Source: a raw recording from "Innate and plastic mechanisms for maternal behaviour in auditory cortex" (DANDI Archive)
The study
The authors imaged calcium in excitatory or inhibitory neurons of the auditory cortex of female mice, pup-naive or co-housed with a mother and litter, while playing pure tones, pup calls or calls morphed in tempo. They ask how much of the cortex's sensitivity to pup calls is innate, and how experience and oxytocin shape it.

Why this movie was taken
It is one of many recordings collected to compare sound responses across cell types and experience; it was not chosen for what it shows and may be uneventful. Mouse EV105 (C57BL/6) is a pup-experienced, co-housed virgin female; left auditory cortex, in vivo two-photon imaging. The single grey panel shows a calcium indicator (name not recorded) in inhibitory neurons; a cell brightens as calcium rises with firing. Pure tones in half-octave steps were played, but sound times are not stored, so brightening cannot be matched to a tone. The clip runs 0 to 59.14 s, 232 frames about 0.26 s apart, from raw frames 615-848 of 1450. A 3-frame (0.8 s) running mean and slight smoothing blur fast changes; contrast is fixed (gamma 0.7). Motion and bleaching are uncorrected, so image shifts can mimic signal changes. Scale and depth are not recorded; orientation may be rotated or mirrored.

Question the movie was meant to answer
Do inhibitory neurons in an experienced female's auditory cortex change their calcium signal while tones are played, and if so, which cells and when?

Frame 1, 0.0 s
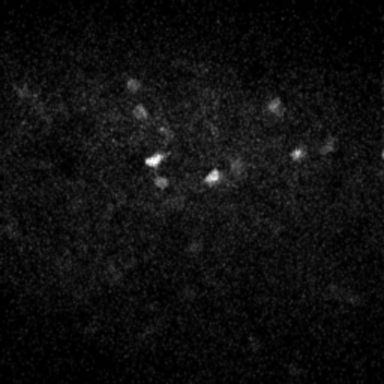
Inhibitory interneurons of the auditory cortex release GABA onto excitatory neurons and each other, and so shape how strongly, how long and how selectively the cortex answers sound. Tone-driven input arrives from the thalamus and neighbouring cortical neurons; when an interneuron fires, voltage-gated channels admit calcium, which the indicator binds and reports as a brighter soma. Calcium is then pumped out over hundreds of milliseconds or longer, so the signal outlasts the spikes. In other work, co-housing with pups alters cortical inhibition; here the test is whether these cells in an experienced female change calcium during tones.

About ten somata stand out, scattered and well separated, as expected if only the inhibitory minority carries the indicator. Two are much the brightest: an elongated cell extending a short stub, probably a proximal dendrite, and a wedge-shaped cell a few soma widths away. A smaller cell is moderately bright. Others, including the round neighbour of the elongated cell and the diffuse one beside the wedge-shaped cell, are faint. High resting calcium or ongoing firing could explain the bright pair, but so could more indicator or better focus. One frame gives only this baseline; activity will have to show as change within a cell.

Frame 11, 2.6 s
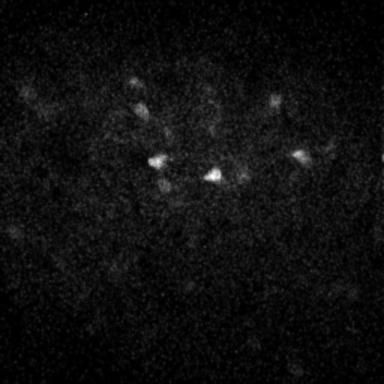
The two brightest interneurons regain brightness after a brief dip and then the elongated one drops again, too abruptly for falling calcium, so the brain is probably moving through the focal plane. The elongated cell dips by 0.5 s, and both it and the wedge-shaped cell are brightest, at the display ceiling, at about 1.0-1.8 s. Between 1.8 and 2.3 s the elongated cell then loses more than a third of its signal, while the wedge-shaped cell loses only about a tenth. Indicators release calcium over several hundred milliseconds or more, whereas this fall is about as sharp as the frame averaging allows.

Several somata also shift and change outline: the moderately bright cell broadens by 2.6 s, and the round neighbour fades by about a third. A soma cannot reshape itself in a second, so movement exposing different slices of each cell fits better than a shared bout of firing. The background glow, probably labelled dendrites and axons, swells by about a tenth near 1.8 s, so a little real activity in the pair is possible. Nothing suggests that the round neighbour was recruited.

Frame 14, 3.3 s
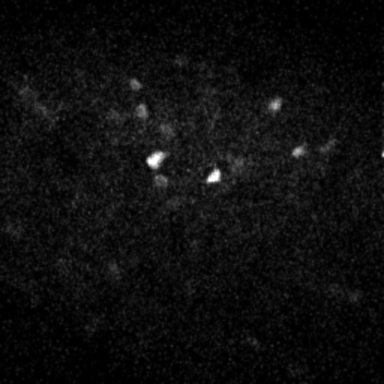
The elongated interneuron regains its brightness, most likely because the brain settles back toward its earlier depth and the focal plane again cuts through its brighter part. It recovers mostly by 2.8 s and then holds, while the wedge-shaped cell, which had lost little, changes little. The dip lasts about three running means, which is what a single displaced raw frame would leave; calcium could hardly fall and recover so fast. As the elongated cell recovers, the moderately bright cell loses its broadened flank and shrinks to a small spot, a thin process beside it sharpens, and the round neighbour shifts closer to the elongated cell. Calcium entry cannot move or reshape somata.

A burst in the elongated cell could still add to the rise. The isolated soma beyond the moderately bright cell also brightens, but it moves and sharpens too, so it is not clear evidence of firing. The round neighbour stays dim, now with a slightly darker centre, perhaps a nucleus that excludes the indicator.

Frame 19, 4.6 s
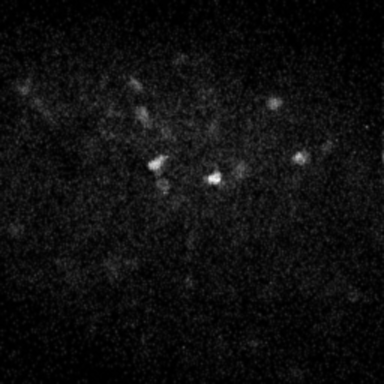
The brain most likely slips back toward the depth it reached near 2.6 s, so the focal plane again cuts different slices of the same interneurons. The two brightest cells stay bright until about 4.1 s, then dim together abruptly by 4.6 s, the elongated cell by about a third and the wedge-shaped cell by about half as much, while the wedge-shaped soma flattens. In the same half second the moderately bright cell regains its broad, rounded outline, its neighbouring process fades, and the diffuse cell beside the wedge-shaped one becomes clearer. Falling calcium would dim a cell without redrawing it, so lower firing in the pair is possible but not needed.

The repeat of the 2.6 s appearance supports movement between similar depths. Each dip is again only about one raw frame long, and they recur about 2 s apart. That pattern suits a brief repeated jerk, perhaps slow deep breaths or faster breathing caught only when it coincides with a scan, although posture shifts are possible. The round neighbour now shows a clearer rim around a dark centre, strengthening the reading of an indicator-free nucleus, but it does not brighten. No cell gives convincing evidence of a sound response.

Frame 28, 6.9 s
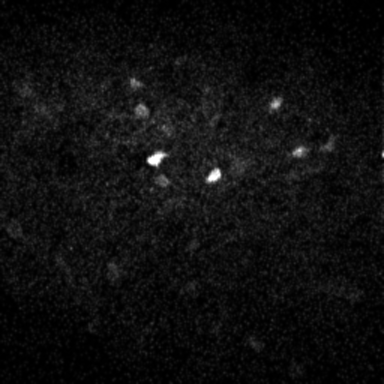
The brain probably keeps rocking through the focal plane, carrying the same interneurons through another cycle, with no firing response that can be separated from it. The two brightest cells recover by 5.1 s, hold through 5.6 s, dim together by about a quarter at 6.1-6.4 s and are bright again by 6.9 s, when both again reach the display ceiling and could hide a further calcium rise.

The diffuse cell beside the wedge-shaped one does the opposite, fading when the pair brightens and clearing at 6.1 s. Interneurons do inhibit each other, so GABA from the pair could in principle quiet it. But the moderately bright cell broadens and shrinks in the same rhythm, which GABA would not cause, so cells lying at slightly different depths explain the opposition better. The round neighbour supports this: its rim and dark centre give way to a small filled patch by 6.9 s, probably as the plane leaves its nucleus. The background glow of labelled neurites hardly changes through the dip, which also argues against a field-wide loss of calcium. Dips near 2.5, 4.6 and 6.3 s, with an earlier one at 0.5 s, now recur about every 2 s, so the movement looks roughly rhythmic.

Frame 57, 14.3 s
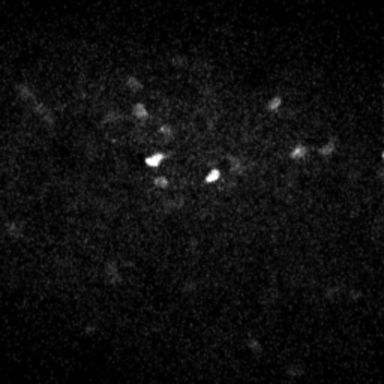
The interneurons keep riding the roughly 2 s movement of the brain, but near 12 s their fine processes brighten more slowly, a change that could be real calcium. The elongated cell dims alone by about a third at 8.7 s. Near 10.8-11.3 s the wedge-shaped cell dims more than the elongated one, and the isolated soma broadens and fades. The moderately bright cell grows brighter and broader in both dips, as a depth change predicts.

From 11.3 to 12.0 s the background glow, probably labelled dendrites and axons, rises by about a fifth across the field and takes roughly 2 s to fall back. It scarcely changed during the earlier dips, so a shared rise in firing could drive it. The faint cell beyond the elongated one more than doubles by 12.0 s and the structure beside the moderately bright cell brightens by about half, but both also sharpen, so focus may contribute.

At 13.1 s the elongated cell again dims alone, by about a fifth, so the bright pair is not strictly coupled. Its soma changes outline and its curved process shows more clearly, which favours a different slice over a drop in its own firing.

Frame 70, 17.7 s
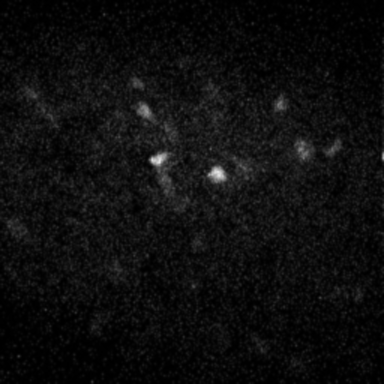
The interneurons give no separable sign of a firing response: about 1.5 s of steady calcium signal ends in another movement of the brain through the focal plane. The bright pair holds until 15.9 s. At 16.1 s both dim, then the wedge-shaped cell stays about a quarter down to 16.6 s while the elongated one recovers, and by 17.2 s the wedge-shaped cell is nearly restored. A short drop in its firing could contribute, but its outline narrows too.

By 17.7 s the field has begun to slide sideways, by roughly a quarter of a soma. The elongated cell is much dimmer, the wedge-shaped cell is broader and less intense, and the moderately bright cell swells into a wide, uneven disc. A curved process, probably a dendrite, now runs from the elongated cell through where the round neighbour lay, much as at 13.1 s, which supports a return to that depth. The round neighbour is no longer distinct, so it has probably left the plane, although averaging across moving frames may blend it with the process. The background glow of labelled neurites creeps up from about 16.6 s, by little more than a tenth, which could be the start of a shared rise in firing or a new depth.

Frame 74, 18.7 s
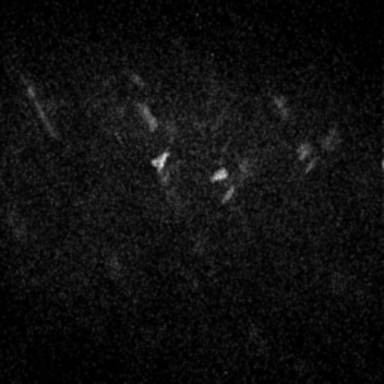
The brain is still moving, and by 18.7 s it probably jumps quickly enough to distort the interneurons as they are scanned, so their calcium cannot be judged reliably here. From 17.7 to 18.4 s the change is gradual. The elongated cell dims and broadens at 17.9 s and then becomes more triangular, its curved process fades, and the diffuse cell beside the wedge-shaped one clears slightly. The thin structure beside the moderately bright cell rounds into a faint disc at 18.4 s, so what I called a process may be the edge of another soma.

At 18.7 s short streaks appear beside both the wedge-shaped and moderately bright cells, offset in nearly the same direction, while several other somata stretch along a similar line. Calcium entering dendrites could light up a process, but not give separate cells matching offsets. Averaging displaced frames explains the streaks better, though a briefly exposed process remains possible. The wedge-shaped cell's dimming therefore need not mean less firing.

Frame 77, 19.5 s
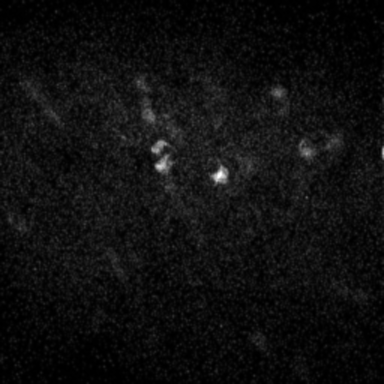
The brain is settling after an abrupt displacement, and the interneurons return in changed slices, so their calcium is still not readable. The streaks beside the wedge-shaped and moderately bright cells keep their positions from 18.7 to 19.2 s and are gone together at 19.5 s. One displaced raw frame would survive in exactly three running means, so this makes a jump near 18.9 s more likely than calcium entering dendrites, and makes the briefly exposed process I allowed less likely.

At 19.2 s a second, curved body appears against the elongated cell, and it persists at 19.5 s. It could be the round neighbour back in the plane, another slice of the same cell, or an averaged copy. The wedge-shaped cell shows no matching double, which argues against a simple copy. That cell becomes star-shaped and brighter by 19.5 s; firing could contribute, but overlap of shifted frames or a new depth would do the same. The moderately bright cell now shows a rim around a darker centre, perhaps a nucleus, while the long edge dendrite fades.

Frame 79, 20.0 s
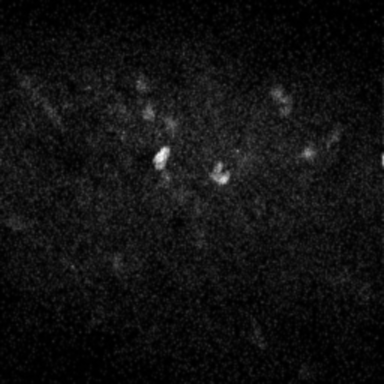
The brain is still shifting as it settles, so calcium in the interneuron somata remains unreadable, although the elongated cell is back as one compact, bright soma. Its two bodies at 19.5 s merge into an irregular mass at 19.7 s, and by 20.0 s a single soma lies between their former positions. The curved body therefore lasts about three running means, which suggests a displaced view of the same cell and weakens my earlier argument against an averaged copy. The cell's regained brightness could include new firing, but reunited images would concentrate its signal anyway.

The moderately bright cell's rim also disappears by 20.0 s, leaving a small spot, so it may have been blended positions rather than a nucleus. The wedge-shaped cell changes from a star to a dimmer crescent with a separate lobe, and the isolated soma gains a second lobe from 19.7 s, although a second cell there is possible. Meanwhile the background between somata, probably labelled dendrites and axons, climbs by about a fifth in half a second. Blurring moves light around but does not create it across the field, so shared firing during the movement is possible; a brighter depth is the main alternative.

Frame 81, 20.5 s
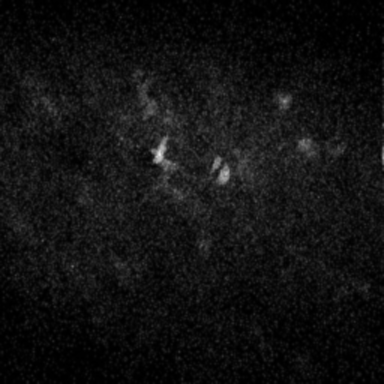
The brain keeps moving through the focal plane, so calcium in the interneuron somata still cannot be read, but the neurites between them stay brighter. The background glow is now about 60% above its level before the movement, across nearly the whole field. Many labelled dendrites and axons taking up calcium together would do this, as movement or arousal can change interneuron firing in other work; a different depth could also contribute while the brain is displaced.

The elongated cell tapers at 20.2 s, then is dimmer and narrower at 20.5 s, with a side spur and a faint curved process trailing from its base. That process resembles the one at 13.1 and 17.7 s, suggesting a return toward that depth. The moderately bright cell again broadens and dims, so reduced firing is not needed to explain the elongated cell's loss.

The wedge-shaped cell passes from crescent to ragged mass to two unequal bodies with a dark gap. Blended displaced frames probably contribute, although a slice through a soma and a neighbouring process could also look like this. The isolated soma is single again at 20.5 s. Its second lobe lasted about three running means, which makes the second cell I allowed there less likely.

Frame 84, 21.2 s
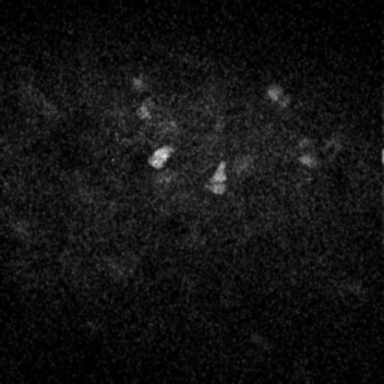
The brain makes another quick displacement, probably near 21 s, and the interneurons' calcium remains unreadable even though the elongated cell regains its brightness. That soma is star-shaped at 20.7 s and a compact, bright oval by 21.2 s, while its curved process fades. Firing could contribute, but loss of the process suggests that the plane has left the depth seen at 20.5 s.

The wedge-shaped cell's two bodies merge at 20.7 s, then separate along a different axis at 21.0 s and nearly meet at 21.2 s. That argues against the soma-and-process slice I allowed earlier. Two smaller somata beyond it also double at 21.0 s, and by 21.2 s the newly appeared lobe of each is the stronger one, as expected when displaced views replace old ones in the average. Their offsets differ in direction, so the tissue probably moved during the scan rather than shifting as a rigid whole. Calcium entry would not double three separate cells together.

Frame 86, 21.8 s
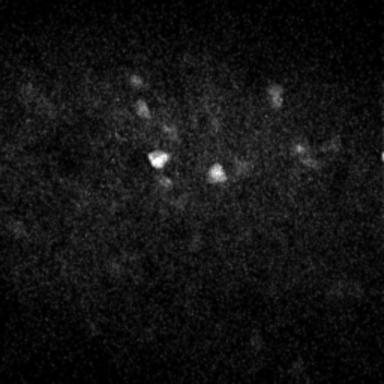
The brain is probably coming to rest, and the background of labelled dendrites and axons remains about 60% brighter than before the movement, so real calcium entry becomes harder to dismiss. A depth change alone should reverse as the tissue returns, yet the glow has not fallen. The bright pair regains a strong signal too, but its outlines are still changing. The wedge-shaped cell's two bodies lie either side of a dark gap at 21.5 s, then become one compact, brighter soma by 21.8 s. That split lasted about three running means, which supports the brief displacement near 21 s. The elongated cell brightens earlier, by 21.5 s, as it flattens, then becomes triangular, and now exceeds its brightness before the movement. A calcium rise could add to either gain, but not redraw both outlines.

A small patch, probably the round neighbour, sharpens near the elongated cell. Settling is incomplete: of the two smaller somata that doubled, one is single at 21.5 s but stretches and dims by 21.8 s, and the other's bright spot moves to its opposite lobe.

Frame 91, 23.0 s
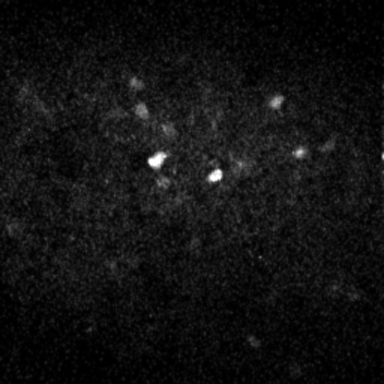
As the brain comes to rest by about 22.5 s, several interneurons and the neurites between them are brighter than before the movement, the best sign so far of a real calcium rise. The background glow peaks near 22.3 s, about 70% above its level at 16 s, and only then begins to fall, although the outlines are steady and the field lies close to its old position. The isolated soma, the faint cell beyond the elongated one and the outermost of the somata beyond that are each 35-45% brighter than at 12-16 s. The bright pair sits near the display ceiling, which could hide part of its rise.

Stronger laser light or a brighter plane would raise every cell, but the moderately bright cell and the soma next to the faint one return only to their old levels. A selective rise, perhaps driven by movement or arousal, fits better. It is not proven: the structure beside the moderately bright cell stays dimmer than before, so the plane is not exactly the same. The round neighbour shows a rim around a dark centre at 22.5-22.8 s, again consistent with a nucleus, without exceeding its earlier brightness. A bright point in the faint cell is gone by 23.0 s.

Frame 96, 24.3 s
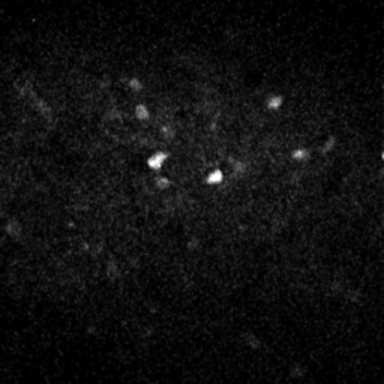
The raised signal in the neurites is decaying smoothly, as calcium clearance would make it do after a burst of shared firing, while the somata hold nearly steady outlines. From its peak near 22.3 s the background glow has lost about half of its excess by 24.1 s, a fall over nearly 2 s with no jump in position. Firing that tails off would stretch the indicator's own decay in this way; slow drift in depth could contribute. The isolated soma is still well above its level before the movement, whereas the faint cell beyond the elongated one begins to dim.

The bright pair stays near the display ceiling, so a modest calcium change could be hidden. The wedge-shaped cell gradually widens from an oval back to a wedge by 23.8-24.3 s, and the elongated cell holds until 24.1 s, then looks broader and about a tenth less intense. Fine structure elsewhere supports some drift: the edge dendrite and the thin structure beside the moderately bright cell both sharpen from about 23.8 s. The round neighbour becomes slightly clearer, but its shifting shape makes this weak evidence of recruitment.

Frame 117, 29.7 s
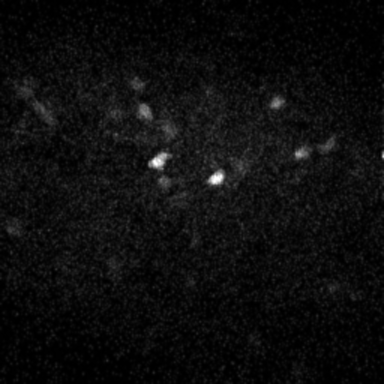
The earlier rise in the interneurons subsides, and near 27 s the neurites and the faint cell beyond the elongated one brighten again, a possible second bout of firing. The background glow is back to its level before the movement by 25.3-26.4 s, and the isolated soma loses its excess over the same time. From 26.4 to 27.4 s the glow rises again by about a fifth across the field, then falls away by 29.7 s, without the displacement seen near 20 s.

Over 27.1-29.2 s the faint cell is more than half as bright again as at 26 s and keeps much the same outline, a soma with one bright point, before becoming broad and diffuse at 29.7 s. Two seconds of steady brightness suits calcium better than the short movement dips do. The structure beside the moderately bright cell brightens at the same time, so a small change in depth remains possible.

The bright pair stays near the display ceiling for most of the interval, with small dips in the elongated cell, so small calcium rises could be hidden. By 29.7 s the elongated cell is dimmer and mottled, while the wedge-shaped cell hardly changes. The round neighbour only weakens late, so nothing indicates that it was recruited.

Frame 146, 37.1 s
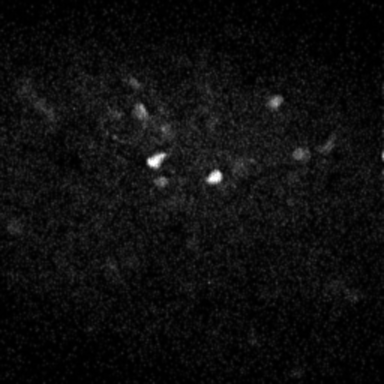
The roughly 2 s movement returns, and the elongated interneuron dims several times while the wedge-shaped cell hardly follows, so no sustained response can be separated from motion. The elongated cell drops by more than a third near 32.0-32.3 s, then by about a fifth to a quarter near 33.5, 34.6 and 36.6 s, recovering after each; it is smooth, with its stub clear, at 35.8 and 37.1 s. A dip in its own firing is possible, but it becomes mottled and broad, and the isolated soma and another beyond the faint cell dim with it at 32.0 s. Movement that affects some depths more than others therefore remains likelier.

The wedge-shaped cell sags by about a tenth to 33 s and recovers by 37.1 s, too slowly for a jerk, so slow drift or a small change in resting calcium could cause it. The round neighbour is about a third weaker near 30-36 s than in the first half-minute and begins to return at the end. The moderately bright cell spreads into a dimmer disc by 37.1 s as the structure beside it narrows to a thin line, which fits tilt or uneven drift across the field. The background glow is at its lowest near 32 s, so there is no sign of a shared bout of firing.

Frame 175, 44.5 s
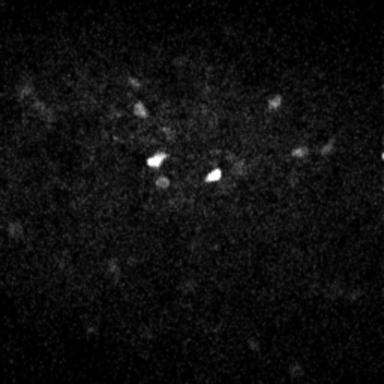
Three brief dips interrupt the interneurons' high resting calcium level, and movement of the brain probably causes all of them. Both bright cells hold near the display ceiling at 38.4-39.4 s, dim together near 40.5 s, again at 42.0 s and again at 43.8 s, and recover between, the elongated cell to full brightness by 43.3 and 44.5 s. It loses a third to a half each time and the wedge-shaped cell about a fifth to a quarter. The dips come about 1.7 s apart and each lasts about three running means, so single displaced raw frames would produce them. Inhibition shared by the pair could recur like this, but calcium could hardly fall and recover so fast. At 42.0 and 43.8 s the elongated cell becomes mottled, the moderately bright cell swells back into a disc and the isolated soma fades and changes outline.

The background glow of labelled neurites rises only slightly between 40.5 and 45 s, by a tenth or so. By 44.5 s the round neighbour shows its clearest rim around a dark centre since 22.8 s, again while the pair is bright. A cytoplasmic calcium rise would also make the rim stand out, so weak recruitment is possible. However, the soma looks wider and rounder, which favours a slice through its middle.

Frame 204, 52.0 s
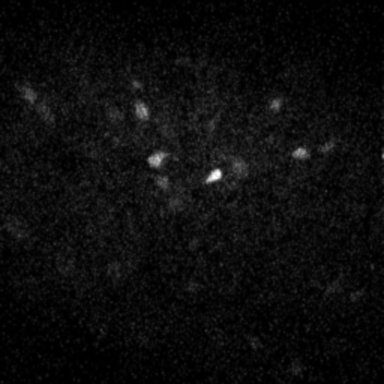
The interneurons keep their high resting calcium between dips, but the brain probably moves through the focal plane about every 2 s, so no sound response can be separated. The elongated cell dims slightly at 45.3 s, then by about a third or more near 47.3, 49.8 and 52.0 s, when it is also mottled, and is bright again between. The wedge-shaped cell follows clearly at 47.1 and 52.0 s but loses only about a tenth at 49.4-49.9 s. Shared inhibition could quiet the pair, yet at 47.1 and 52.0 s the diffuse cell beside the wedge-shaped one clears and a faint patch appears beyond the round neighbour. The moderately bright cell also changes outline, gaining a second curved lobe at 47.1 s and a broader soma at 52.0 s. Changing depth explains these together; silencing alone would not.

The background glow of labelled neurites stays almost level, which also argues against shared silencing. The round neighbour loses its clear rim from about 49 s and becomes an irregular patch at little more than half its brightness by 52.0 s. Falling calcium could weaken it, but its altered shape favours a new slice, making the recruitment I allowed at 44.5 s less likely.

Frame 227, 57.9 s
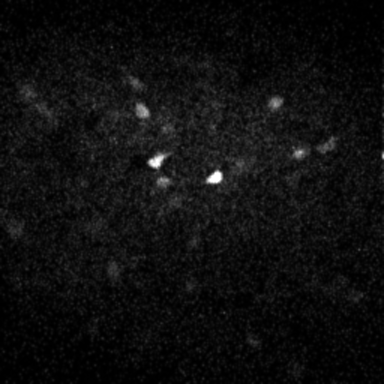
The interneurons return to their high resting calcium level through the same repeated focal shifts, until the neurites between them begin to brighten at the end. The bright pair recovers by 53.0 s, and both cells dim near 54.0-54.3 s, the elongated cell by about 40% and the wedge-shaped cell by about a fifth. The elongated cell dips by about a quarter at 55.8-56.3 s, while the wedge-shaped cell reaches its highest level, so a shared pause in firing does not fit. The diffuse cell beside the wedge-shaped one again clears at 54.0 s and fades as the pair recovers, and at 55.8 s the wedge-shaped soma changes outline while another soma grows a tail.

The round neighbour is a ring at 53.0, 54.0 and 55.8 s but a small filled patch at 54.8 and from 56.8 s. That fits slices alternating between its nucleus and the cytoplasm above or below it, rather than recruitment.

From 57.1 to 57.9 s the background glow of labelled neurites rises by more than a fifth, and the structure beside the moderately bright cell and the isolated soma brighten too. Shared calcium entry could do this. The structure also broadens, supporting the suggestion that it is the edge of another soma, so focus may contribute.

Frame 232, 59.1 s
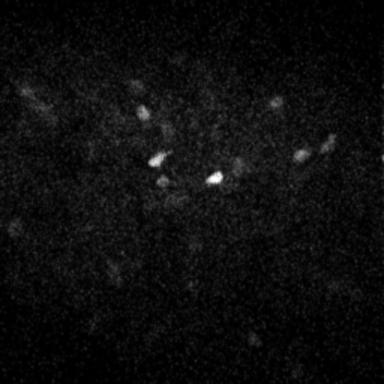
The interneurons' neurites reach a small peak at 58.1 s and fade again, and the brain probably slips through the focal plane once more as the clip ends. The background glow stands about a quarter above its level at 57.1 s and loses most of that by 59.1 s, as a brief shared bout of firing would make it do; the isolated soma peaks with it but then fades faster than calcium usually clears, so depth contributes there. The bright pair holds until 58.4 s, then both dim from 58.6 s, the elongated cell more by 59.1 s, while the wedge-shaped soma flattens. A shared pause in firing could contribute. However, the diffuse cell beside the wedge-shaped one clears in step, the moderately bright cell swells from a spot into a disc, and the edge dendrite sharpens, as a depth change predicts.

Over the whole minute, no single interneuron soma gives a calcium response that stands clear of movement, but the slow rises in the neurites, largest near 20-25 s, probably are calcium. They could be driven by sound, movement or arousal, since sound times are missing. Motion-corrected traces aligned to tones, ideally with a calcium-insensitive marker, would be needed to tell.

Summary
Inhibitory interneurons release GABA to control how strongly and selectively the auditory cortex answers sound. When they fire, calcium enters and the indicator brightens; clearance is slower, so the signal outlasts the spikes. Here an elongated and a wedge-shaped cell stayed far brighter than the other labelled interneurons. Brief dips recurred roughly every 2 s for much of the minute, mostly deepest in the elongated cell (for example 2.3, 4.6, 6.4, 8.7, 32.0, 40.5, 42.0, 43.8, 47.3, 49.8, 52.0, 54.0 and 59.1 s). Many lasted about one raw frame, too short for calcium to fall and recover, while other somata changed outline or brightened, so brain movement explains them best. From about 17.7 to 22 s stronger movement smeared or doubled somata. During it the background of labelled dendrites and axons rose by about 70%, peaked at 22.3 s when the somata were nearly settled, and decayed over about 3 s. Smaller rises followed the same slow course near 12, 27 and 58 s. These are probably real calcium signals.

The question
Partly. Sound times are missing, so nothing can be tied to a tone. The quick dips in the bright pair are not convincing calcium changes: across them the elongated cell lost over a quarter of its signal on average, while the background hardly changed. The best evidence for changing calcium is the background rise at 20-25 s. At 22.5-23.6 s, with stable outlines, the isolated soma and two others were 35-45% brighter than at 12-16 s, while the moderately bright cell and another were unchanged. The faint cell beyond the elongated one also brightened for about 2 s at 27-29 s without changing outline. Small differences in depth are not excluded. The bright pair often reached the display ceiling, so modest responses could be hidden. Lack of a tone response is not shown.

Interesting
1. The neurite signal may report a shared bout of interneuron activity during movement. In another recording from this mouse, with pup calls instead of tones, the same field slid similarly and its background rose by a similar amount; later rises there came without a slide. In auditory cortex, arousal raises some somatostatin neurons and lowers others (PMC10216262), and in striatum the neuropil of labelled interneurons reports their collective firing (PMC6338468). That the rise is calcium is likely; its cause, whether movement, arousal or sound, is a guess. Body and pupil video, a calcium-insensitive marker and sound times would test this.

2. The roughly 2 s movement may be breathing, either slow or sampled too sparsely at about four frames per second, since similar brief dips occur in this mouse with pup calls. Its origin is uncertain. Recording respiration and imaging faster would settle it.

3. The bright pair outshone its neighbours throughout and showed no clear dark nucleus, unlike the round neighbour at times. They could be a tonically active subtype, or cells overfilled with indicator, although saturation and blur could hide a nucleus. The elongated cell sometimes dimmed alone (8.7, 13.1, 32.0 s); it may receive its own inhibition or, more likely, be thinner in depth. Depth stacks, targeted spike recording and staining for parvalbumin, somatostatin and VIP would help.

